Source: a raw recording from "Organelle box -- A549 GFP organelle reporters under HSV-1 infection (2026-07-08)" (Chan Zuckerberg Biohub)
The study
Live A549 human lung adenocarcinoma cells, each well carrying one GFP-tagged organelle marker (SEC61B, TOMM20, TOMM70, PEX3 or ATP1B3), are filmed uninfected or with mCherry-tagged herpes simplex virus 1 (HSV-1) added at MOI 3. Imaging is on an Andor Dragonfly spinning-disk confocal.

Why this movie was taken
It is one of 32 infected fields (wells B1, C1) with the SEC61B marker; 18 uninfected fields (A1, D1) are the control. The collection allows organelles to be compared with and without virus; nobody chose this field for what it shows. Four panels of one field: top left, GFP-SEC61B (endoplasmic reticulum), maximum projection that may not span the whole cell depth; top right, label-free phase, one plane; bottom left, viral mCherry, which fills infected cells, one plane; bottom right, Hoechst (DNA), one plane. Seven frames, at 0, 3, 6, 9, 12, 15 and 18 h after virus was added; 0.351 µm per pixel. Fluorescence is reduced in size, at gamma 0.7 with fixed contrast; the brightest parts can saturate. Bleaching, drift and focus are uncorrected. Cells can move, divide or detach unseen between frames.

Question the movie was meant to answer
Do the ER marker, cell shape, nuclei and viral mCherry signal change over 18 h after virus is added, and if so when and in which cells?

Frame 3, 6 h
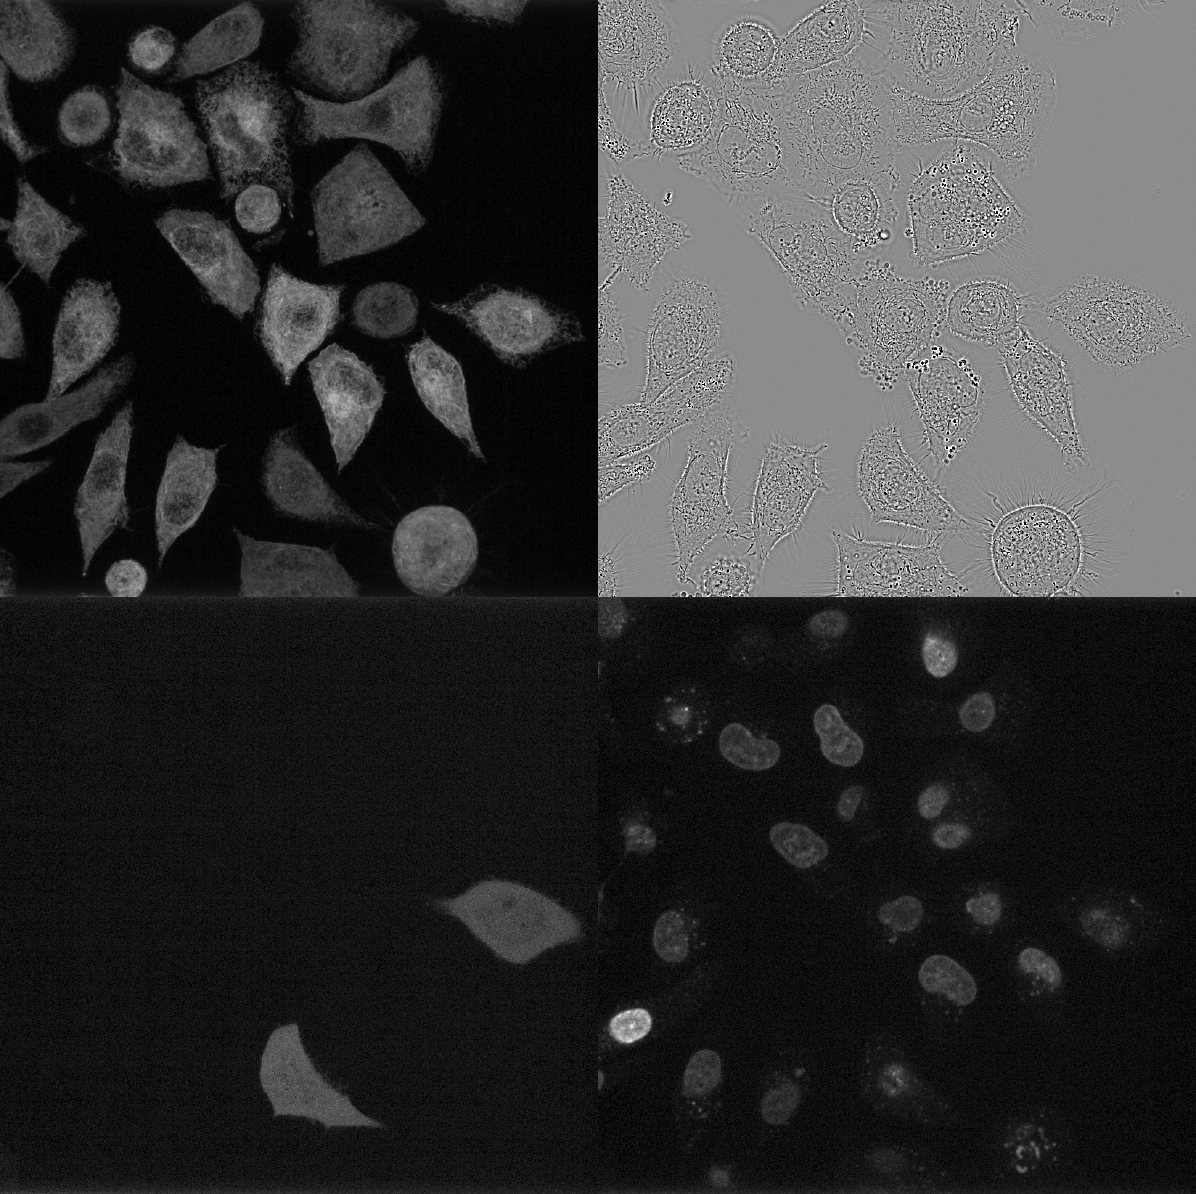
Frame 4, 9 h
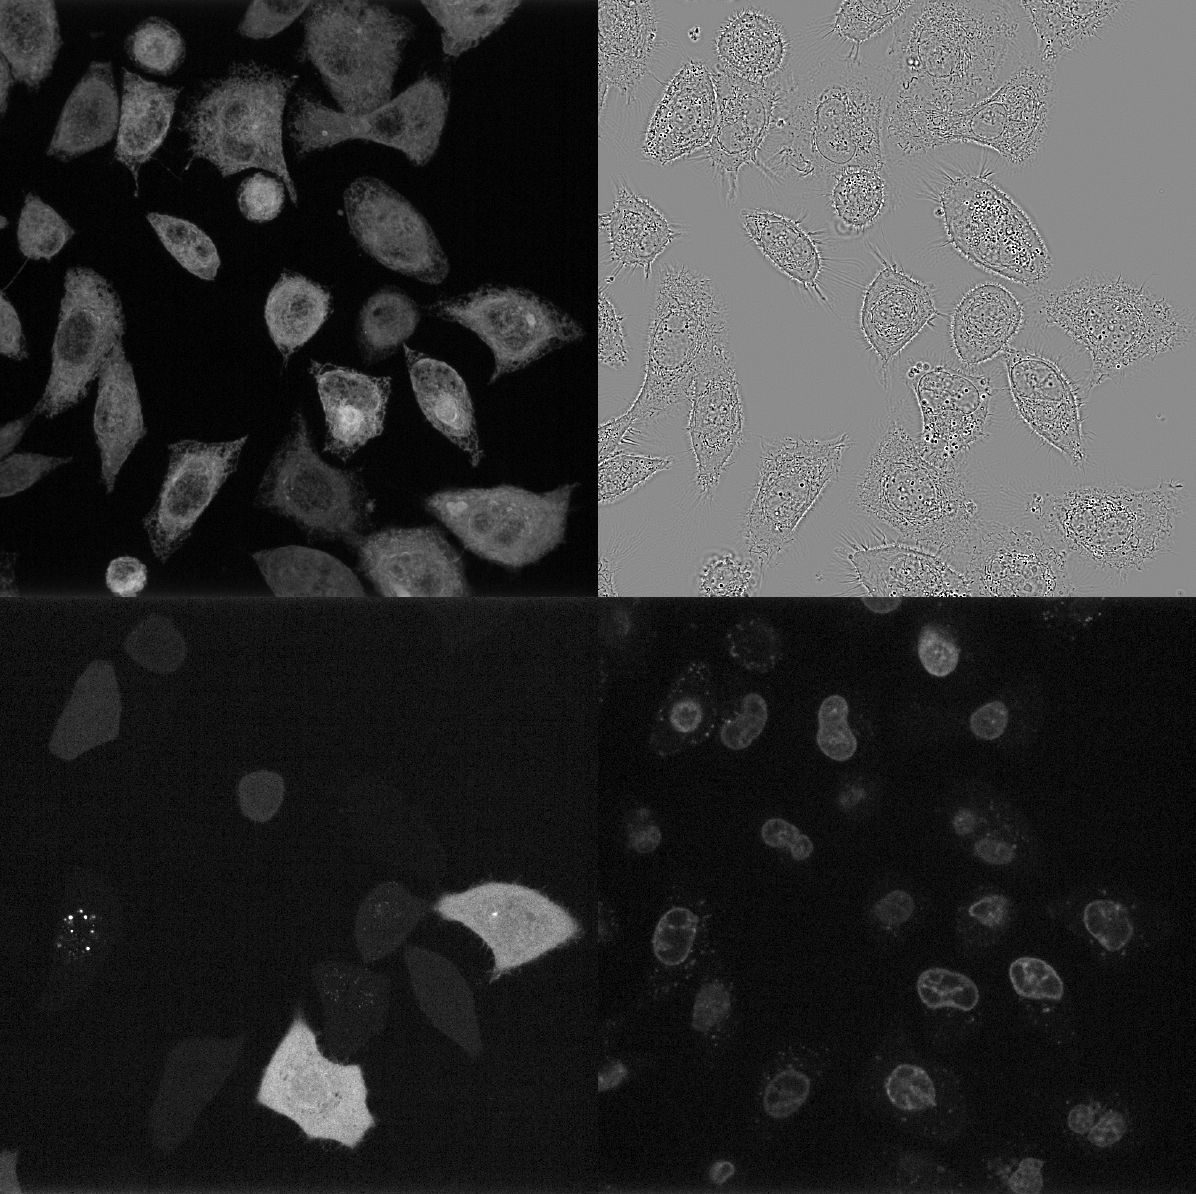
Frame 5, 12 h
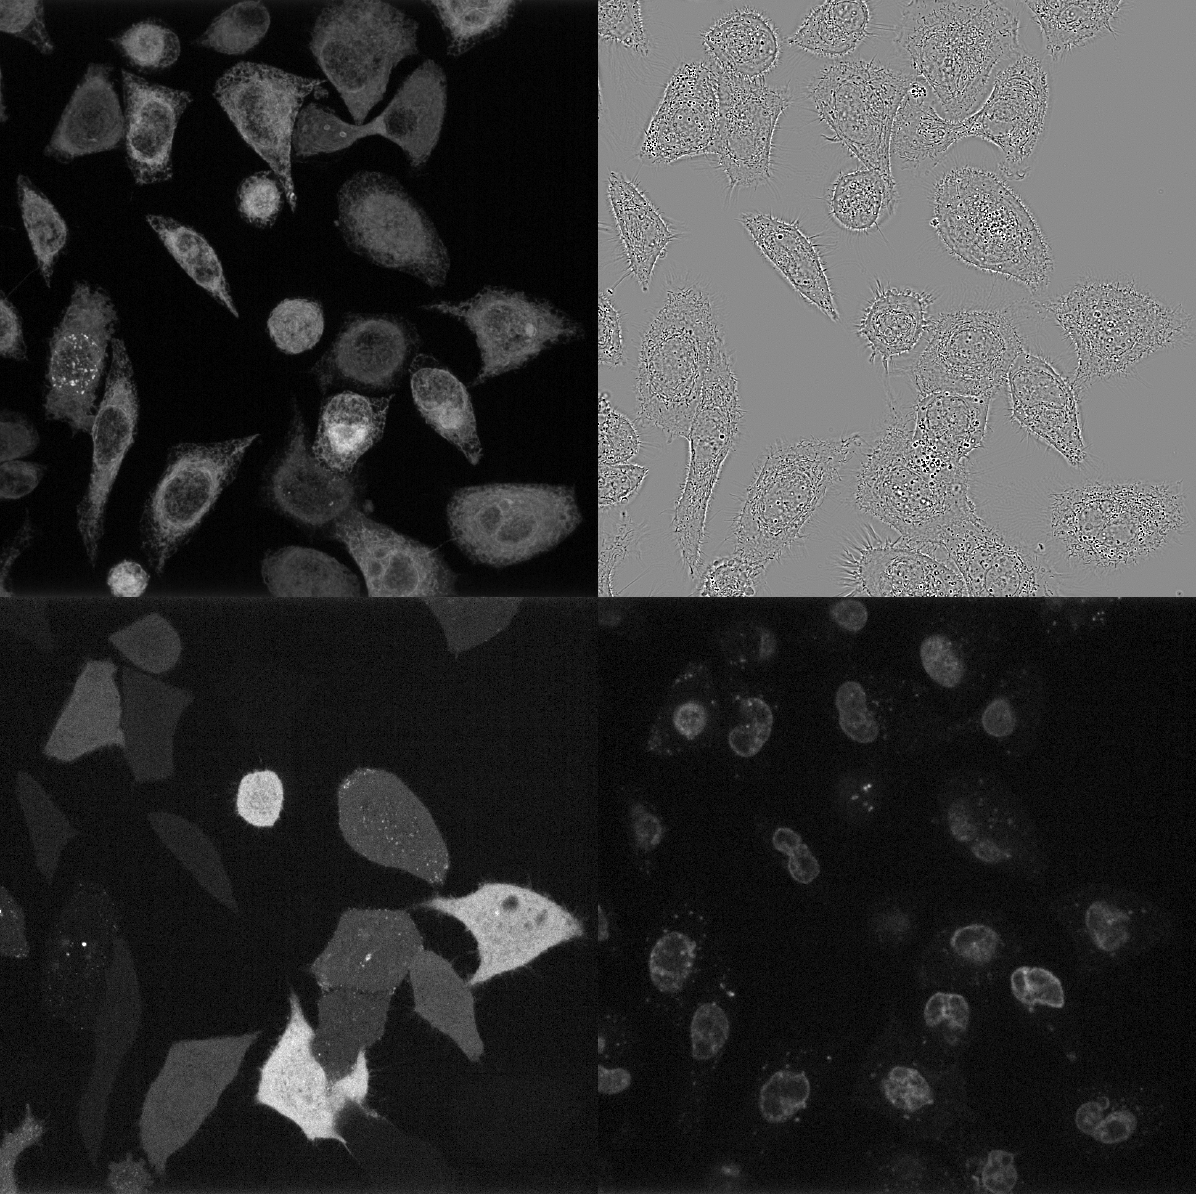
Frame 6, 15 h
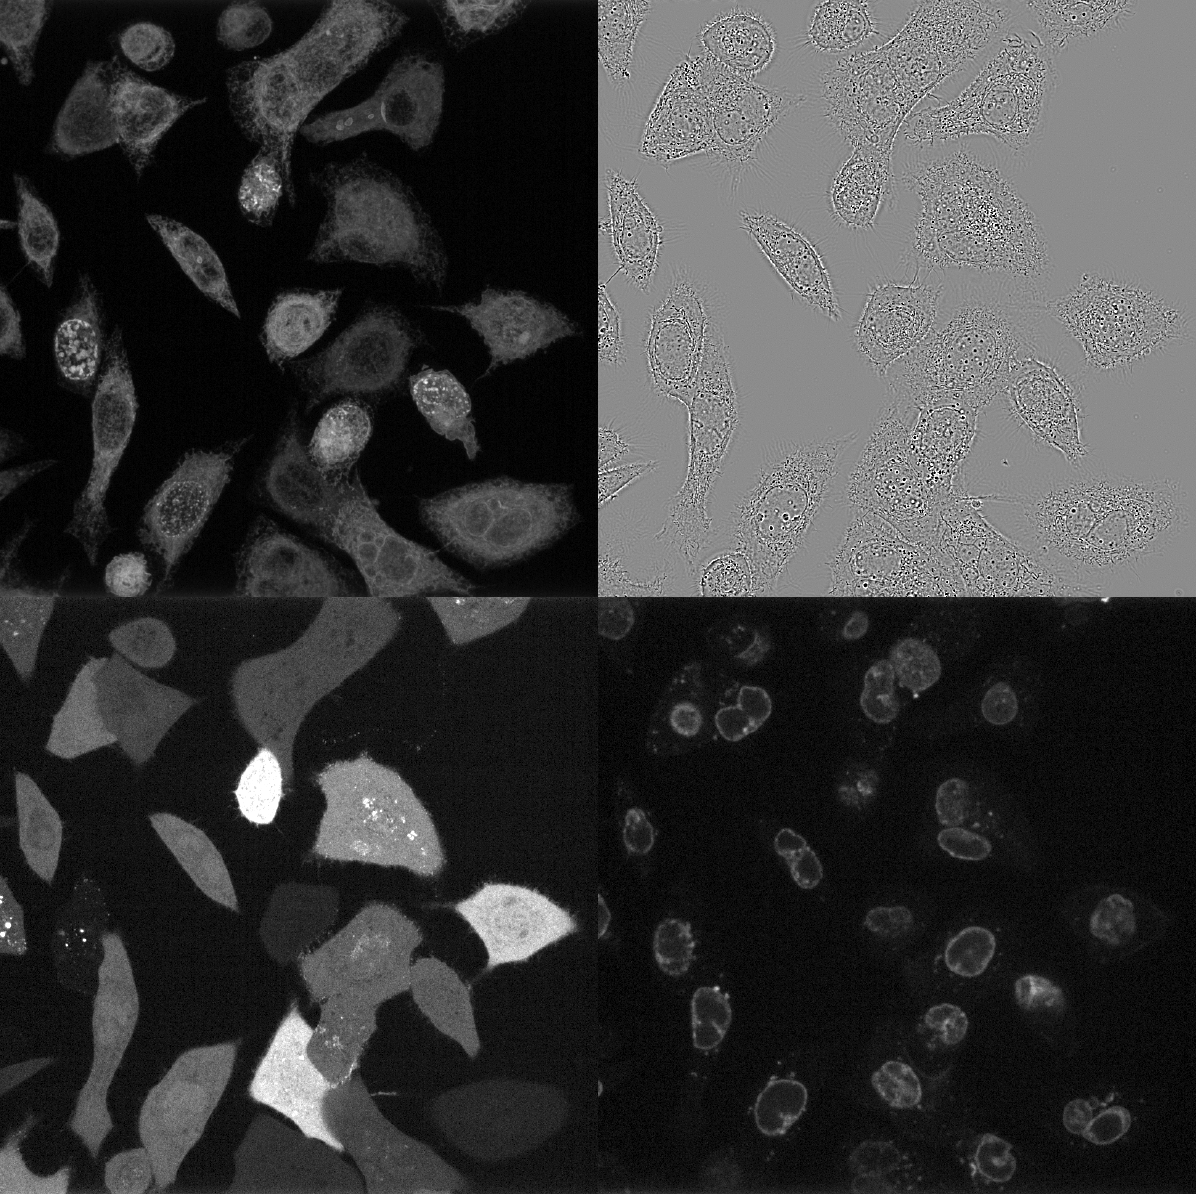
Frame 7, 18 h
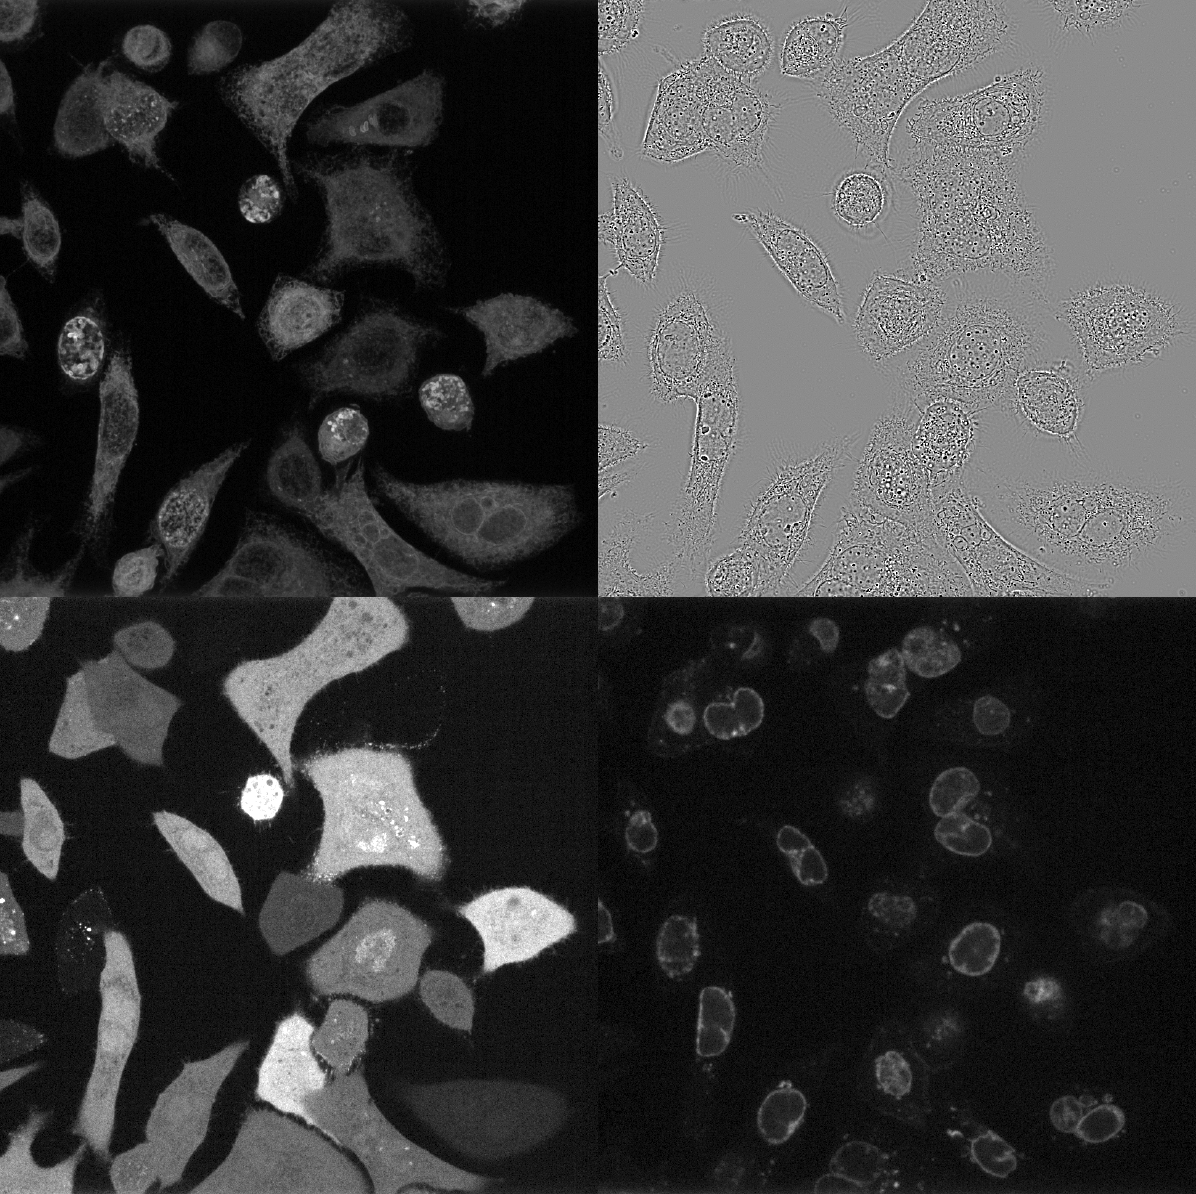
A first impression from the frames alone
SEC61B gathers into coarse clumps over the nucleus, even in a cell that barely expresses the viral reporter. Seen: SEC61B changes from a smooth or lacy pattern to bright puncta (12 h), then coarse clumps within the nuclear outline (15-18 h). The dimmest reporter cell does this strongly, while many bright reporter cells keep a spread network. According to the notes, the clumps do not coincide with that cell's mCherry puncta, which argues against bleed-through. Established: HSV-1 capsids leave through the nuclear envelope, which is continuous with the ER. Inference: ER or nuclear-envelope membrane may be remodelled in a subset of infections, at a stage or in a state not reported by mCherry. A projection cannot say whether the clumps lie in, above or beside the nucleus.

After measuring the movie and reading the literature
Late in herpes infection, ER marker clumps over nucleus
Eighteen hours after herpes simplex virus was added, an endoplasmic-reticulum marker formed bright clumps over 21 of 81 scored nuclei in four infected fields, against 1 of 51 in two uninfected fields; whether the clumps lie inside, above or below the nucleus is not known.

First, what is missing. The GFP picture is a maximum projection, so it cannot say whether the clumps are in, above or below the nucleus, and projection could by itself have put them 'over' it. There is no second ER marker, and rounded uninfected cells were too few to serve as a control. Mechanism is therefore inference.

What is seen is a change in the ER marker late in infection. At 18 h I scored bright clumps over 21 of 81 nuclei in four infected fields from two wells and 1 of 51 in two uninfected fields, the one being off-centre; without the field in which it was noticed the count is 15 of 63. Shuffled samples of infected fields gave 0/54 at 0 h, 0/61 at 9 h, 0/46 at 12 h and 8/49 at 15 h. Scoring was semi-blind. Two automatic measures did not support it: whole-field counts were higher in controls, since lacy ER is counted, and median nuclear texture was similar.

The named dim cell shows the sequence best. Its nucleus is dark in lacy ER at 9 h with Hoechst at the rim, speckled at 12 h, and full of coarse clumps inside a bright rim at 15-18 h. Nucleus-to-ring ratio rises from 0.62 to 5.97; the ring dims fivefold. Nuclear signal nearly doubles from 9 h but ends only slightly above its 0 h value (219 versus 195), so loss of surrounding ER drives most of the change. This was measured in one cell. Its clumps do not follow mCherry or Hoechst, and nothing saturates.

That cell is an exception. Clumped nuclei have more mCherry (median 345 versus 221), and the dimmest quartile has 1 clumped of 21. A state hidden from the reporter is thus not supported as a rule, although 13 of 22 of the brightest nuclei had no clear clumps.

The likeliest cause (about 0.6) is late viral remodelling of ER and nuclear envelope. Collapse of ordinary ER around a shrinking nucleus (0.2) and protein inclusions (0.15) remain. One round cell lacked coarse clumps at 6-12 h and clumped later, so rounding alone seems not enough.

The nearest paper I opened shows an ER protein forming intranuclear puncta and tubules in KSHV infection. For HSV-1, ER condensation at the nuclear rim is attributed to pUL34 in a paper I could not read and which may already show this. What is left as new is the live time course and its frequency. The archived 3D stacks would settle depth.

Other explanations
1. Ordinary ER collapsed above or below the nucleus as cells round or shrink, made to look nuclear by the projection: about 0.2. For: infected cells round up, controls rarely do; too few rounded controls to test, so the control count does not exclude it. Against: one round cell lacked coarse clumps at 6-12 h, and 0/61 infected nuclei at 9 h were clumped, when many cells were already rounded.
2. GFP-SEC61B in nuclear protein-quality-control inclusions (VICE-like): about 0.15. For: compact clumps within the nuclear outline. Against: VICE domains are reported to form at 2-3 h (abstract), these late. No marker to test it.
3. Tag overexpression or dying cells, not virus-specific: about 0.04. Untested for dying controls.
4. Bleed-through or saturation: about 0.01. Against: cell A's negative correlations and no saturation; tested in that cell only.

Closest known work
Nearest opened: PMC12548478 (passages). In KSHV lytic cells the ER protein VAPA goes from mainly peripheral ER to bright intranuclear puncta and tubules. Same kind of picture, also in maximum projections; differs in virus, protein, fixed cells, 72-96 h.
Nearest for this virus, NOT readable: Maeda et al. 2017, 'HSV-1 UL34 protein regulates the global architecture of the endoplasmic reticulum in infected cells' (PMC5446647). It may already show this. Known to me only as the citation in PMC12204162 (opened) for ER condensation around the nuclear rim.
PMC6406291 (opened): VAPB NE:ER ratio 1.18 to 1.80 by 16 h of HSV-1; a rim, no clumps in the passages read.
PMC6681629 (opened): EM of nuclear-membrane folds and invaginations in Us3-deleted HSV-1.
PMC8412291 (opened): HSV-2 egress complex makes invaginations or protrusions in transfected cells; smooth rim in wild-type infection.
PMC7948757 (opened) and PMC12716837 (opened): no ER result in the passages returned. PMC2752995 (abstract): VICE domains. PMC9262197 (abstract).
Left as new: the 3-hourly live sequence of SEC61B puncta growing to clumps while nearby ER dims, measured in one cell, with per-nucleus frequency.

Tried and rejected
Whole-field clump counts and clustering: no separation; controls had more objects. Per-nucleus texture CV: similar medians, so not used for the group claim. Independence from mCherry as a rule: rejected. Bleed-through and saturation: rejected for cell A. Rounding as sufficient cause: weakened, not excluded. Not done: depth, second marker, rounded controls, the remaining fields, independent scorer.

